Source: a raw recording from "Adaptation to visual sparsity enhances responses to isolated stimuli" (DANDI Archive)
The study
The authors image genetically targeted neurons of the motion-vision pathways in the optic lobe of living, head-fixed fruit flies viewing light and dark patterns, and ask whether and how these neurons adapt to stimulus sparsity, that is, whether contrast changes are rare and isolated or dense.

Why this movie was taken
It is one of many recordings across cell types and flies, collected to compare responses to different stimulus statistics; it was not chosen for what it shows. Tm3 neurons (ON-pathway medulla cells) of a 2-7-day-old female express GCaMP6f (brighter = more calcium). One optical plane. Top: fluorescence. Bottom: difference from each pixel's median in this clip (grey none, white brighter, black dimmer). The clip is one minute, starting 3.3 min into a 15 min recording: 195 frames, each averaging 4 raw frames at a stated 13 frames/s, about 0.31 s apart. Stimulus identity and times, spatial scale and orientation are not recorded. Images are background-subtracted and smoothed. Large alignment jumps were undone in 22 raw frames; remaining whole-image jumps are not neural. Speckle is photon noise, paired black and white edges may be motion, and faint stripes stray stimulus light.

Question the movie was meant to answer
Does calcium in Tm3 neurons change during visual stimulation, and if so when, where and in which direction?

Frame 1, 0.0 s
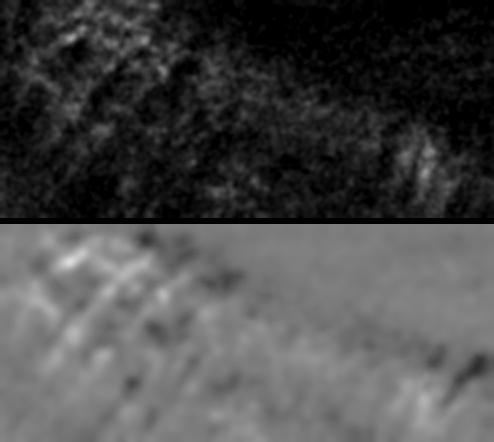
Tm3 neurons carry brightness-increase signals through the fly's medulla. Each has a cell body in the medulla rind, arbors at several depths along roughly one or a few columns, and an axon running on to the lobula. In other work, light hyperpolarises L1, whose glutamate inhibits its targets, so Tm3 is released from inhibition; but GABA-dependent steps also help, and removing the glutamate receptor GluClα from Tm3's own cell type does not abolish its ON responses [PMC6845231]. Tm3 then depolarises, calcium enters, and its terminals help excite the motion-detecting T4 cells. GCaMP6f reports that calcium with a decay of a few hundred milliseconds, so brief responses may span only one or two of these frames. The experiment asks whether these transients change with how densely contrast changes arrive.

At the outset Tm3 calcium is low to moderate and patchy. Weak fluorescence follows a curved band of neuropil, with thin, parallel oblique processes at one end, probably neurites running along columns, and a brighter forked group at the other; which layers these are cannot be told. The tissue is displaced bodily from its usual position, which by itself pairs raised and lowered patches. Allowing for that shift, the outermost oblique processes and inner part of the fork are near their clip median and most other arbors below it, so this frame alone does not show a visual response.

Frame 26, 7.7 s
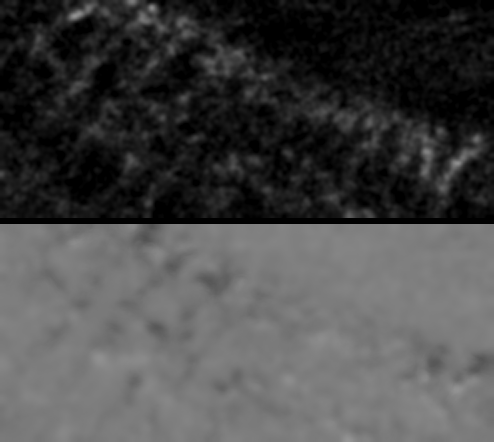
Tm3 neurons pass calcium rises across the neuropil in a set order, from the fork through the middle of the band to the oblique processes, in about 0.6 s. At 0.3 s the inner oblique processes and the cluster beside them are clearly raised even after allowing for the displaced tissue; by 1.2 s GCaMP6f is weak everywhere. A faint passage crosses at 2.8 to 3.1 s, first in the half of the band toward the fork, then in the shallow obliques. All arbors sink to a deep low by 4.6 s. The fork then nearly doubles by 5.5 s, the whole band is bright at 5.8 s, and the outermost obliques flare at 6.2 s. A second, smaller fork rise at 6.5 s is followed by the obliques at 7.1 s, and by 7.7 s most arbors are near or below median.

Both ends are bright at 6.5 s with the middle quiet because one rise is leaving as the next enters. The structures hold nearly the same positions from 0.9 s on, so motion explains this poorly. Because medulla columns map visual space, the order probably reflects a bright feature moving across successive columns, releasing Tm3 from inhibition; without stimulus times this remains a guess. The median includes responses, so lying below it may simply be rest.

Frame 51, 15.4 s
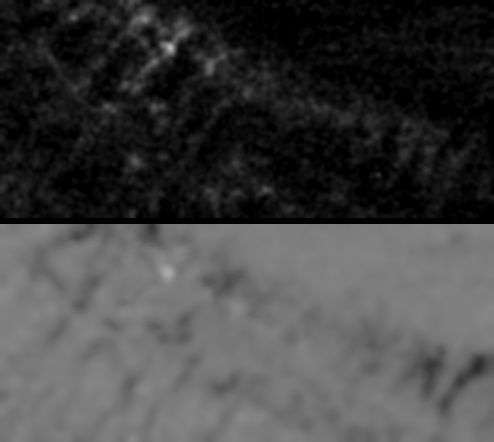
Tm3 neurons send a clear calcium rise across the neuropil and then fall into a long quiet spell broken by one more passage. The fork rises at 8.0 s, the band at 8.3 s and the oblique processes at 8.6 s, easing by 8.9 s and below median by 10.2 s. Weaker rises reach the mid-band at 9.2 s and the obliques at 9.5 s while the fork sinks well below its median. Nearly every arbor is low by 11.7 s. At 12.9 s the half of the band toward the fork, including several parallel strands, rises well above median; the mid-band and cluster follow modestly at 13.2 s and the outermost obliques climb from well below median to about median at 13.5 s. Arbors are low again by 14.2 s, and at 15.4 s one oblique process has a local rise with the fork very dim.

The whole tissue is displaced from 12.9 to 13.5 s, which fills the difference image with false bright and dark strands. After allowing for that shift the ordered rise remains, so it is a real calcium change, though modest. The repeated order suits a bright feature crossing successive columns. Low values may be rest or renewed inhibition as those columns see darkness; nothing here separates them.

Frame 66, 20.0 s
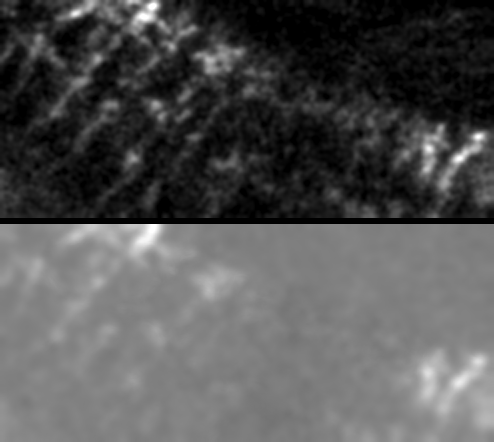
Tm3 neurons are activated in overlapping passages that all run from the fork side toward the oblique processes. At 16.0 s the band near the fork and the fork itself climb out of their low, and by 16.3 to 16.6 s the obliques are raised. The band beside the fork brightens at 17.2 s and the obliques by 17.5 to 17.8 s; the band again at 18.2 s, then the inner obliques and cluster at 18.5 s, by when the fork is well below median. Nearly everything has dropped by 19.1 s. The fork flares at 19.4 s, the mid-band and cluster at 19.7 s, and at 20.0 s the obliques are bright just as the fork rises again, with the mid-band between them quiet. Each arbor's rise lasts no more than about a second.

Structures stay in register from 18.5 to 20.0 s, so these swings are mostly calcium. At 18.5 s deeper stretches of the oblique neurites brighten with the shallower ones, suggesting depolarisation reaches arbors at several depths. Both ends bright without the middle is explained by two successive passages about 0.6 s apart, which favours bright features moving across neighbouring columns over separate patches.

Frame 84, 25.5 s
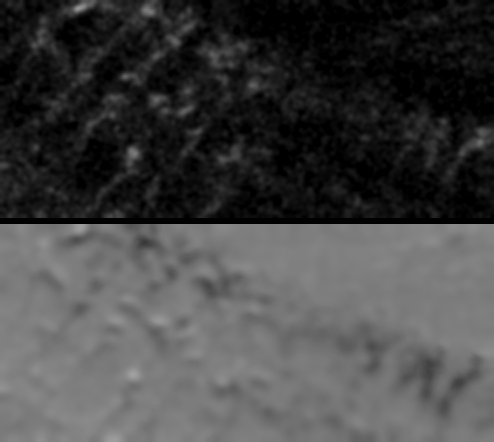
Tm3 neurons carry several calcium rises from the fork to the oblique processes, the last shared by most of the imaged neuropil, then fall below their median. The fork's rise at 20.0 s fills the band at 20.3 s and makes the cluster and inner obliques very bright at 20.6 s; by 20.9 s the fork is slightly below median while they are still fading. The fork rises again at 22.5 s, the band beside it at 22.8 s with the outer obliques still low, the cluster at 23.1 s and the outermost obliques at 23.4 s. A stronger fork rise at 23.7 s overlaps this one, giving the broadest activation so far, and reaches the cluster and deep patches at 24.0 s and the obliques by 24.3 s. It is nearly gone at 24.6 s, and by 25.5 s the fork and neighbouring band are clearly dim.

The fork keeps its shape as it brightens, supporting calcium over motion. The broad rise is therefore probably two closely spaced bright features crossing the columns, rather than brightening of all of them together; the later dimming fits the end of the response, with or without renewed inhibition. Paired edges among the oblique processes at 25.5 s make their apparent dips less certain.

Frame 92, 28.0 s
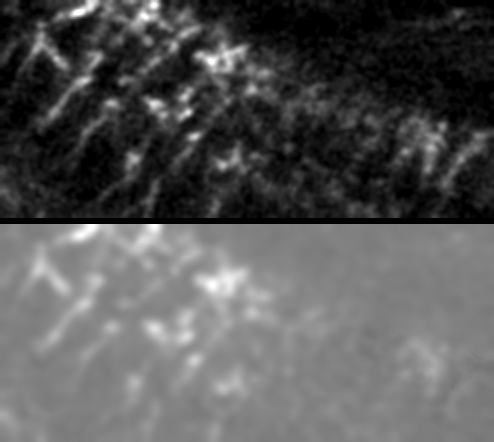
Tm3 calcium rises twice at the fork, and the second rise sweeps the neuropil to end in a strong flare of the oblique processes. At 25.8 s the fork and neighbouring band are still well below median. By 26.5 s the fork is bright while the oblique processes and cluster are at their lowest since 15.4 s; as it fades at 26.8 s the mid-band and then, by 27.1 s, the inner obliques recover toward median. The fork returns at 27.1 s, strongest in its outer prong, and at 27.4 s its inner prong reaches its highest level yet. At 27.7 s the band from cluster to fork is bright, with a deeper strip beneath it. By 28.0 s that band has fallen close to median and the oblique processes and cluster have flared along much of their length.

The structures sharpen largely in place, so this is mainly calcium. Shallow and deep arbors brighten together, again suggesting that depolarisation spreads through each neuron. The outer prong peaking just before the inner one, then band, then obliques, is the order of every earlier strong rise, so a moving bright feature reaching one column after another explains it better than changing patches.

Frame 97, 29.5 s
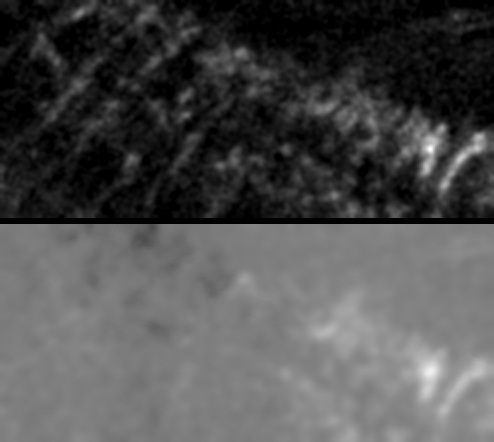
Tm3 neurons finish one passage at the oblique-process end while further rises enter at the fork, so the ends appear to alternate. Most of the flare fades by 28.3 s, about as fast as GCaMP6f can report, so the calcium influx behind it was probably brief; at the same moment the fork rises modestly. The outermost oblique processes then brighten again at 28.9 s, about 0.6 s after the fork, while their inner neighbours are only slightly raised and the fork has dipped below median. The fork is bright again from 29.2 s, outer prong first, and by 29.5 s the inner prong, neighbouring half of the band and a deeper strip have joined it, with the oblique processes slightly below median.

The structures stay nearly in place, so this is mainly calcium. The ends differ because each rise takes about 0.6 s to cross: when the obliques respond to one, the fork has already recovered or begun the next. This fits a moving sequence of bright features releasing Tm3 column by column. The deeper strip again suggests depolarisation reaching several arbors.

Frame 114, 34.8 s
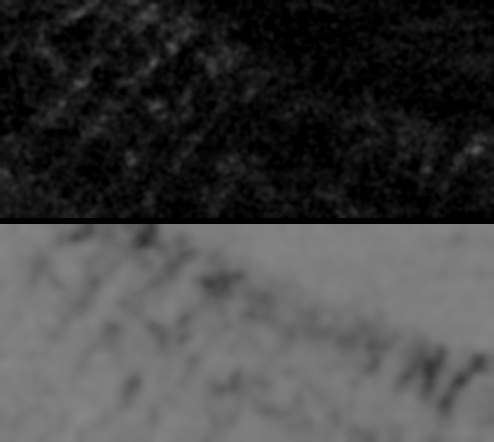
Tm3 neurons go from repeated passages to a calcium low that itself travels across the neuropil. The fork's rise at 29.5 s reaches the cluster and inner obliques at 29.8 s, and most arbors are near or below median by 30.5 s. The fork rises alone at 31.4 s, a deep patch below the cluster at 31.7 s and the outermost oblique processes at 32.0 s; by then a second fork rise has begun, which lights the band and deep patches at 32.3 s and makes the outermost obliques flare at 32.6 s. At 32.9 s the outermost processes and outer prong are still bright. The fork is well below median by 33.5 to 33.8 s, the mid-band follows, the cluster is low by 34.2 s and the outermost processes last, so that by 34.8 s almost every arbor, shallow and deep, is dim, as low as in the opening seconds.

Because the fall runs in the same order as the rises and the dark shapes match the arbors in place, calcium loss explains it better than a focus shift. Probably a wide dark or unchanging region crossed the columns, ending the drive; whether inhibition also cut tonic calcium entry cannot be told. The outer prong's long elevation from 31.4 to 32.9 s is several brief rises in quick succession, since it returns close to median at 31.7 and 32.3 s.

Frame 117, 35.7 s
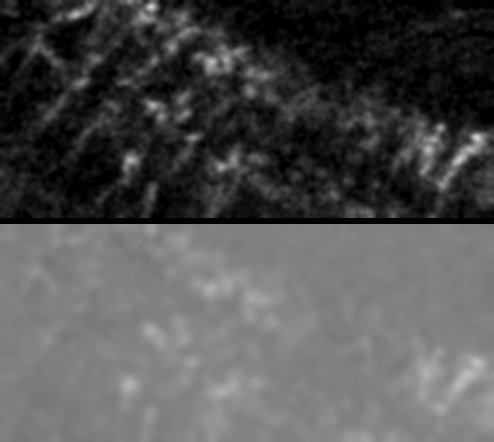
Tm3 neurons recover from the widespread low in sequence across the neuropil, starting at the fork. By 35.1 s the fork has climbed back partway toward its median while every other arbor stays dim. By 35.4 s it is well above median, the band up to mid-length has returned to or slightly above it, and deeper patches on that side have brightened; the cluster and oblique processes are still clearly low. By 35.7 s these too have recovered, with the cluster, mid-band and deeper patches above median and most oblique processes near it. The fork stays bright, its outer prong gaining as the inner one eases.

The sharp active-inactive boundary at 35.4 s argues against a focus change restoring the whole image. Light probably reached successive columns, releasing Tm3 from inhibition in each. The fork-first order and the delay of about 0.6 s to the obliques repeat those of the earlier strong rises, and the preceding fall travelled the same way, so a pattern moving in one direction fits better than patches switching separately.

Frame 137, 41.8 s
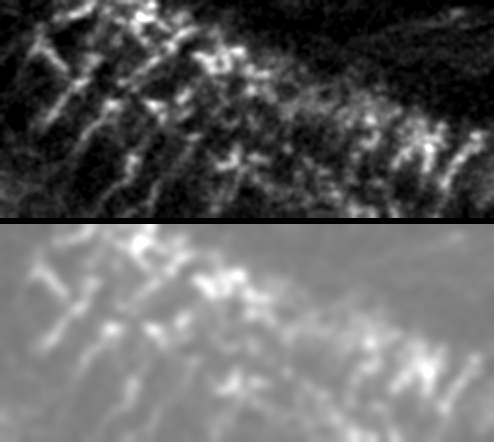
Tm3 neurons pass several calcium rises from fork to oblique processes, the last of them the strongest shared rise noted so far. The recovery reaches the cluster, deep patches and outermost obliques strongly at 36.3 s, by when the fork is near median; by 36.6 s the outermost obliques and mid-band remain raised. Most arbors are near or below median by 37.8 s, though blur and paired edges make the dip at the fork uncertain. The fork is bright alone at 38.8 s, the neighbouring band and deeper strip at 39.1 s, and the obliques rise weakly at 39.4 s. A fork rise at 40.3 s reaches the cluster and a deep patch at 40.6 s and the outer obliques at 40.9 s, when the fork is already back near median. At 41.2 s the fork flares to its highest level yet with the cluster near median; the band, cluster and deep patches join at 41.5 s while the outer obliques are still low, and by 41.8 s nearly every arbor, shallow and deep, is bright.

The neurites hold their positions through this last rise, so calcium explains most of it, though sharper focus may add some. The fork again leads and the obliques close the sequence about 0.6 s later; their activity at 40.9 s belongs to the previous passage. A broad bright region moving across the columns probably released Tm3 from inhibition in turn.

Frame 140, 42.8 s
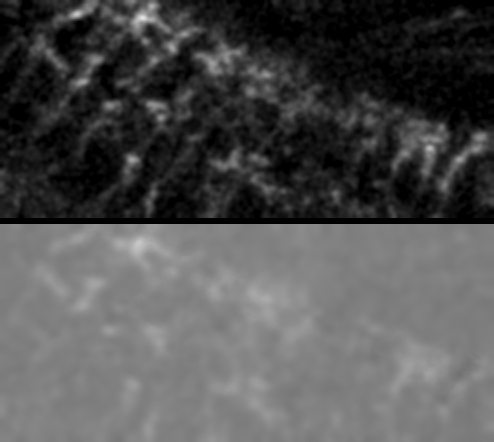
Tm3 calcium drains from nearly all the arbors within a second, in a staggered order. By 42.2 s the fork, the neighbouring band and the deeper strip on that side have dropped sharply, while the oblique processes, cluster and deep patch below the cluster hold their peak. By 42.5 s the cluster and that deep patch have fallen together, leaving the shallow outer oblique processes brightest and the fork still moderately raised. By 42.8 s most arbors are near or slightly above median. The neurites stay recognisable and nearly in place, so calcium loss explains the fall better than defocus.

Shallow and deep arbors fading together fits a shared loss of depolarisation in the same neurons, with GCaMP6f decay slowing the apparent fall. Unlike at 34.8 s, no broad undershoot has appeared. Renewed L1 inhibition in darkness could end the response, but so could Tm3's own transience, since in other work it responds briefly even to sustained light; without stimulus times these cannot be separated.

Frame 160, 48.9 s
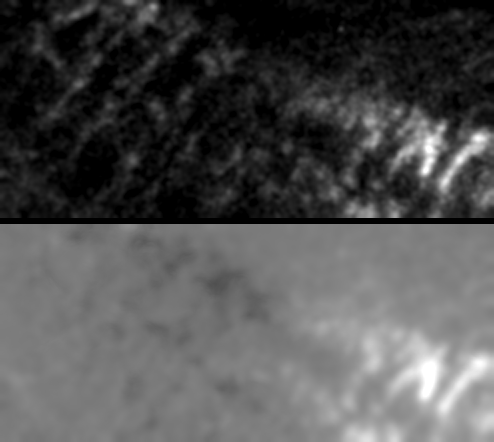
Tm3 calcium now crosses the neuropil in a rapid series of passages, each lighting the fork first, the cluster about 0.3 s later and the outermost oblique processes about 0.3 s after that. The fork rises at 43.4 s, the cluster and deeper patches below it at 43.7 s with the outermost obliques low, and those obliques weakly at 44.0 s. A fork rise at 44.6 s reaches the cluster at 44.9 s and the obliques at 45.2 s; the next, at 45.2 s, ends with the obliques flaring along much of their length at 45.8 s when the fork is near median. The fork is strong at 46.5 s, the band from cluster to fork and a parallel deeper strip at 46.8 s, and the obliques at 47.1 s. The fork again at 47.4 s is followed by the cluster at 47.7 s and outer obliques at 48.0 s. By 48.9 s the fork, nearby band and deeper patches are very bright while the cluster and obliques lie below median.

Paired edges make the oblique dip at 46.8 s uncertain, but the fork keeps its shape in its final rise. The cluster seems to change partners only because it responds midway through each passage. It falls to about median or below between them, at 44.3 and 46.5 s, so it is driven repeatedly rather than held high. A succession of bright features moving one way across the columns explains this better than shifting patches.

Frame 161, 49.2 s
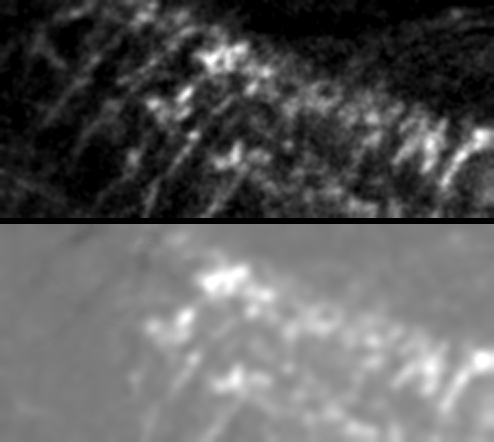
Tm3 calcium spreads from the fork into the middle of the neuropil, where the cluster goes from below its median to strongly active within one 0.3 s sample. The mid-band, the patches beneath the cluster and a deeper patch rise with it, and thin neurites running deeper become visible. The outer prong of the fork stays bright while the inner prong and deep patches nearby ease. The outer oblique processes remain near or slightly below median.

The fork holds its position and the outer obliques do not brighten, so calcium explains this better than a focus change, though the neurites may also be slightly sharper. Simultaneous brightening of arbors at several depths, and of neurites between and below them, strengthens the case for depolarisation reaching much of each neuron; the deepest stretches are possibly axons heading for the lobula. Light probably reached the middle columns just after the fork's, releasing Tm3 there. The order and the 0.3 s step repeat those of the preceding passages, which fits a moving bright feature better than patches that happen to switch in succession.

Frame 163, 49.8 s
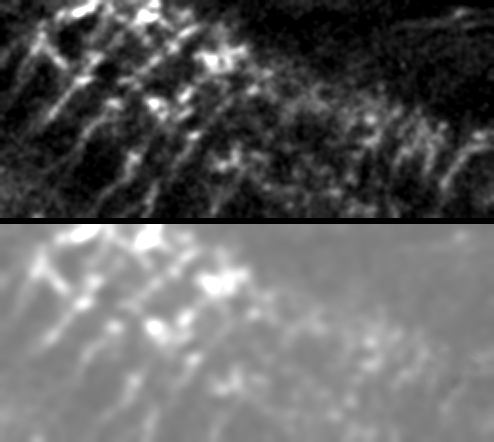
Tm3 activation now completes a passage across the imaged neuropil, from fork through cluster to the oblique processes, in about a second. The obliques jump from at or slightly below median to strongly active by 49.5 s, when the cluster is still very bright, and by 49.8 s their shallowest arbors are brighter still. Behind them the mid-band fades and the outer prong of the fork drops nearly to its median, while the cluster only begins to ease.

The neurites stay almost in place and the two ends change in opposite directions, so this is calcium rather than focus. Deeper stretches of the obliques brighten with the shallow ones, while the deep patch on the fork side of the cluster dims, as expected if each neuron's arbors share its depolarisation. The ordered onset and trailing decay make a bright edge crossing neighbouring columns more plausible here, each released from L1 inhibition in turn; patches switching in succession remain possible without stimulus times.

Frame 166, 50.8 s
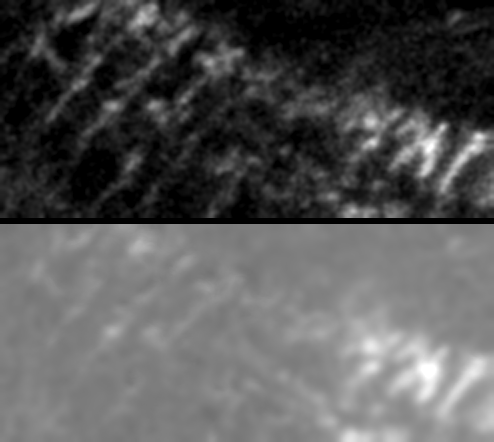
Tm3 neurons at the fork begin a new calcium rise while the previous one is still draining from the oblique processes and cluster. These fade steadily through 50.2 and 50.5 s and are only slightly above median by 50.8 s, their shallow and deep arbors falling together. At 50.2 s the fork is near or slightly below median. By 50.5 s its outer prong is bright alone, with the inner prong still low; by 50.8 s the inner prong has become the most strongly raised, and the neighbouring band and deeper strip have joined in.

The prongs keep their places and activate one after the other, which a focus change would not produce, although the oblique neurites look slightly altered, so a small shift may exaggerate their fade. The inward order matches the start of the last passage, so probably another bright edge or set of patches is reaching adjacent columns and lifting L1 inhibition in turn. This quick return also shows that the fork's neurons can respond strongly again within about two seconds.

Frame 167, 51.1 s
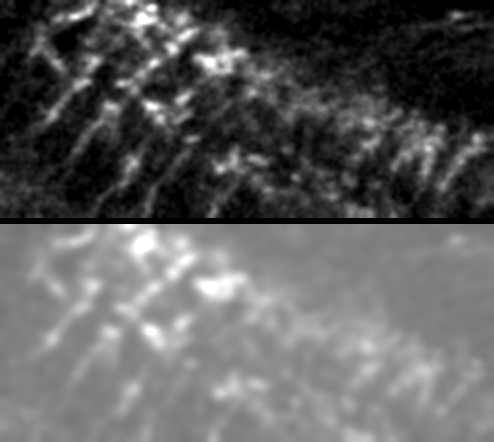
Tm3 neurons at the oblique-process end and in the cluster fire up together within one 0.3 s sample, while calcium at the fork is already falling. The oblique processes go from slightly above median to strongly bright, and the cluster and deep patches beneath it rise with them. The mid-band gains less; the outer prong drops close to its median and the inner prong, though still raised, dims clearly.

Opposite changes at the two ends point to calcium, but several deeper neurites have become sharper and one newly distinct, so a small return of focus probably exaggerates the rise. Activation again runs from fork to obliques, with no resolvable onset delay between cluster and obliques at this sampling. The outer prong's onset at 50.5 s leads the obliques by about 0.6 s, the same onset delay as from 48.9 to 49.5 s, so the pattern probably crosses the columns at an unchanged speed. These neurons peaked only about 1.3 s earlier, so that response did not prevent another strong one.

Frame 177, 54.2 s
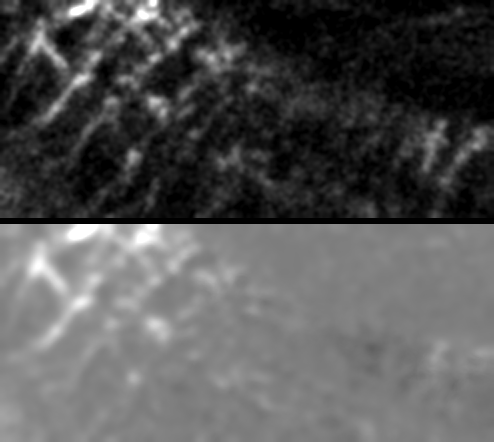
Tm3 neurons carry further calcium rises from fork to oblique processes, ending with activity left only at the outermost obliques. These peak at 51.4 s, and by 51.7 s the obliques and cluster have dropped sharply while both fork prongs and the adjoining band are bright; by 52.0 s this has reversed. At 52.3 s the fork is raised again with the cluster low and the outermost obliques still bright; at 52.6 s the cluster and deep patches beneath it respond. The fork is at its brightest of this interval at 52.9 s, the cluster, deep patches and a deeper strip are active by 53.2 s with the fork still strong, and the obliques flare by 53.5 s. At 54.2 s the outermost obliques are again very bright, the cluster is only slightly raised, and the band beside the fork is below median.

Slight displacement at 51.7 s and weaker deep neurites at 54.2 s make amplitudes uncertain, but opposite changes at the two ends indicate calcium. The apparent alternation is successive rises crossing the tissue in the same direction, the outermost obliques being the last columns reached. The obliques' repeated rises, about 0.6 to 1.5 s apart at their closest, show little sign of fatigue. The cluster also dips between its rises, at 51.7 and 52.3 s, so its long activity is overlapping passages rather than sustained drive.

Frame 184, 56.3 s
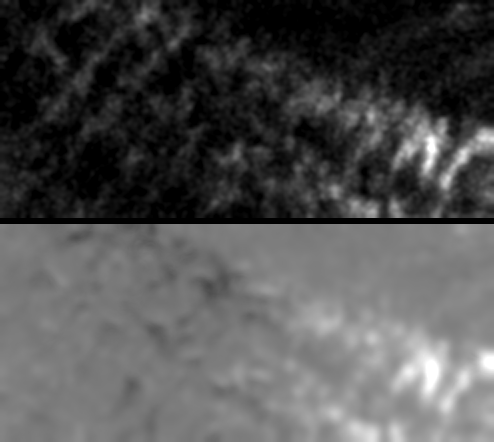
Tm3 calcium falls in sequence from fork to oblique processes, and a new rise starts at the fork before that fall is complete. The obliques fade by 54.5 to 54.8 s. The band beside the fork and the deeper strip rise at 55.1 s, with only a small rise in the inner prong, and the obliques flare at 55.4 s with the cluster and deep patches, while both fork prongs are below median. By 55.7 s the fork is darker still and the band and cluster have dropped, but the outermost obliques remain bright; these fade at 56.0 s. By then the outer prong has flared, the inner one less so. By 56.3 s the inner prong, neighbouring band and deeper strip are strongly active, with the cluster low.

Paired edges and softer neurites make the size of the cluster and oblique dips uncertain, but the fork's reversal is mainly calcium. The flare at 55.4 s was not an isolated event at the oblique end, since the band led it. A travelling fall followed by a rise entering from the same end suits a dark region and then a bright one crossing successive columns, probably withdrawing and then renewing Tm3's drive.

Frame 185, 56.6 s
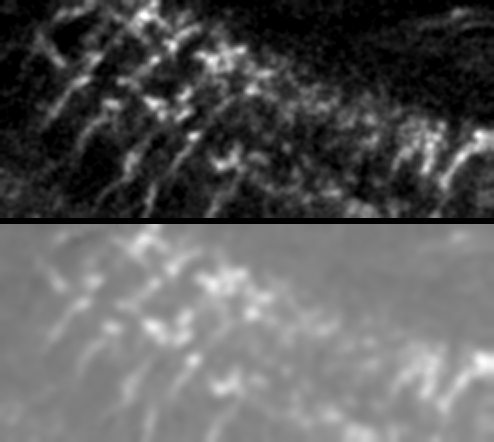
Tm3 activation that began at the fork now takes in the cluster and oblique processes, which go from below median to active within one 0.3 s sample, the cluster and inner obliques strongly and the outermost obliques only partway. The deep patches beneath them rise too, and several neurites running deeper become distinct. The inner prong falls from its peak, and the neighbouring band eases, while the outer prong and deeper strip stay bright.

These opposite changes point to calcium, but processes across the tissue have sharpened, including a faint one outside the band, so returning focus probably enlarges the rise. The softer focus at 56.3 s may likewise have exaggerated the cluster's low.

The outer prong, inner prong and band, then cluster and obliques have activated over about 0.6 s, much as at 50.5 to 51.1 s. This repeat favours a bright feature crossing successive columns and releasing Tm3 in turn; the outermost obliques lagging behind the cluster is what a continuing passage predicts, and patches switching together would not.

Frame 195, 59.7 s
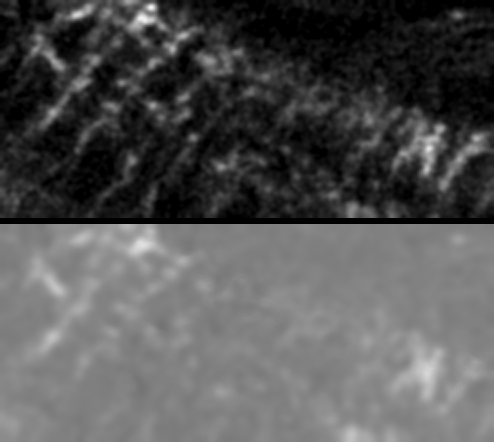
Tm3 neurons finish the clip still cycling through rises that run from fork to oblique processes, without the widespread low seen at 34.8 s. By 57.2 s the fork has fallen, mainly its inner prong, while the oblique processes and cluster stay strong. By 57.5 s the fork, adjoining band and deeper strip are very bright, with the obliques and cluster well down. The cluster and obliques rise together at 57.8 s, and at 58.2 s the outer obliques are strong, the cluster has dipped, and the fork is high again. That second rise fills the cluster and deep patches at 58.5 to 58.8 s and the outermost obliques, brightest at 59.1 s, as the fork falls back. By 59.7 s they and the inner prong remain moderately raised and the cluster is near median.

Opposite changes at the two ends indicate calcium, though the deep neurites' varying sharpness makes amplitudes uncertain. The outer obliques at 58.2 s were answering the 57.5 s rise, not leading the cluster, so the order is unchanged: two bright features in quick succession probably crossed the columns. Tm3 calcium thus rises and falls repeatedly, with the same order and delay across the neuropil throughout; without stimulus times, adaptation to sparsity cannot be judged here.

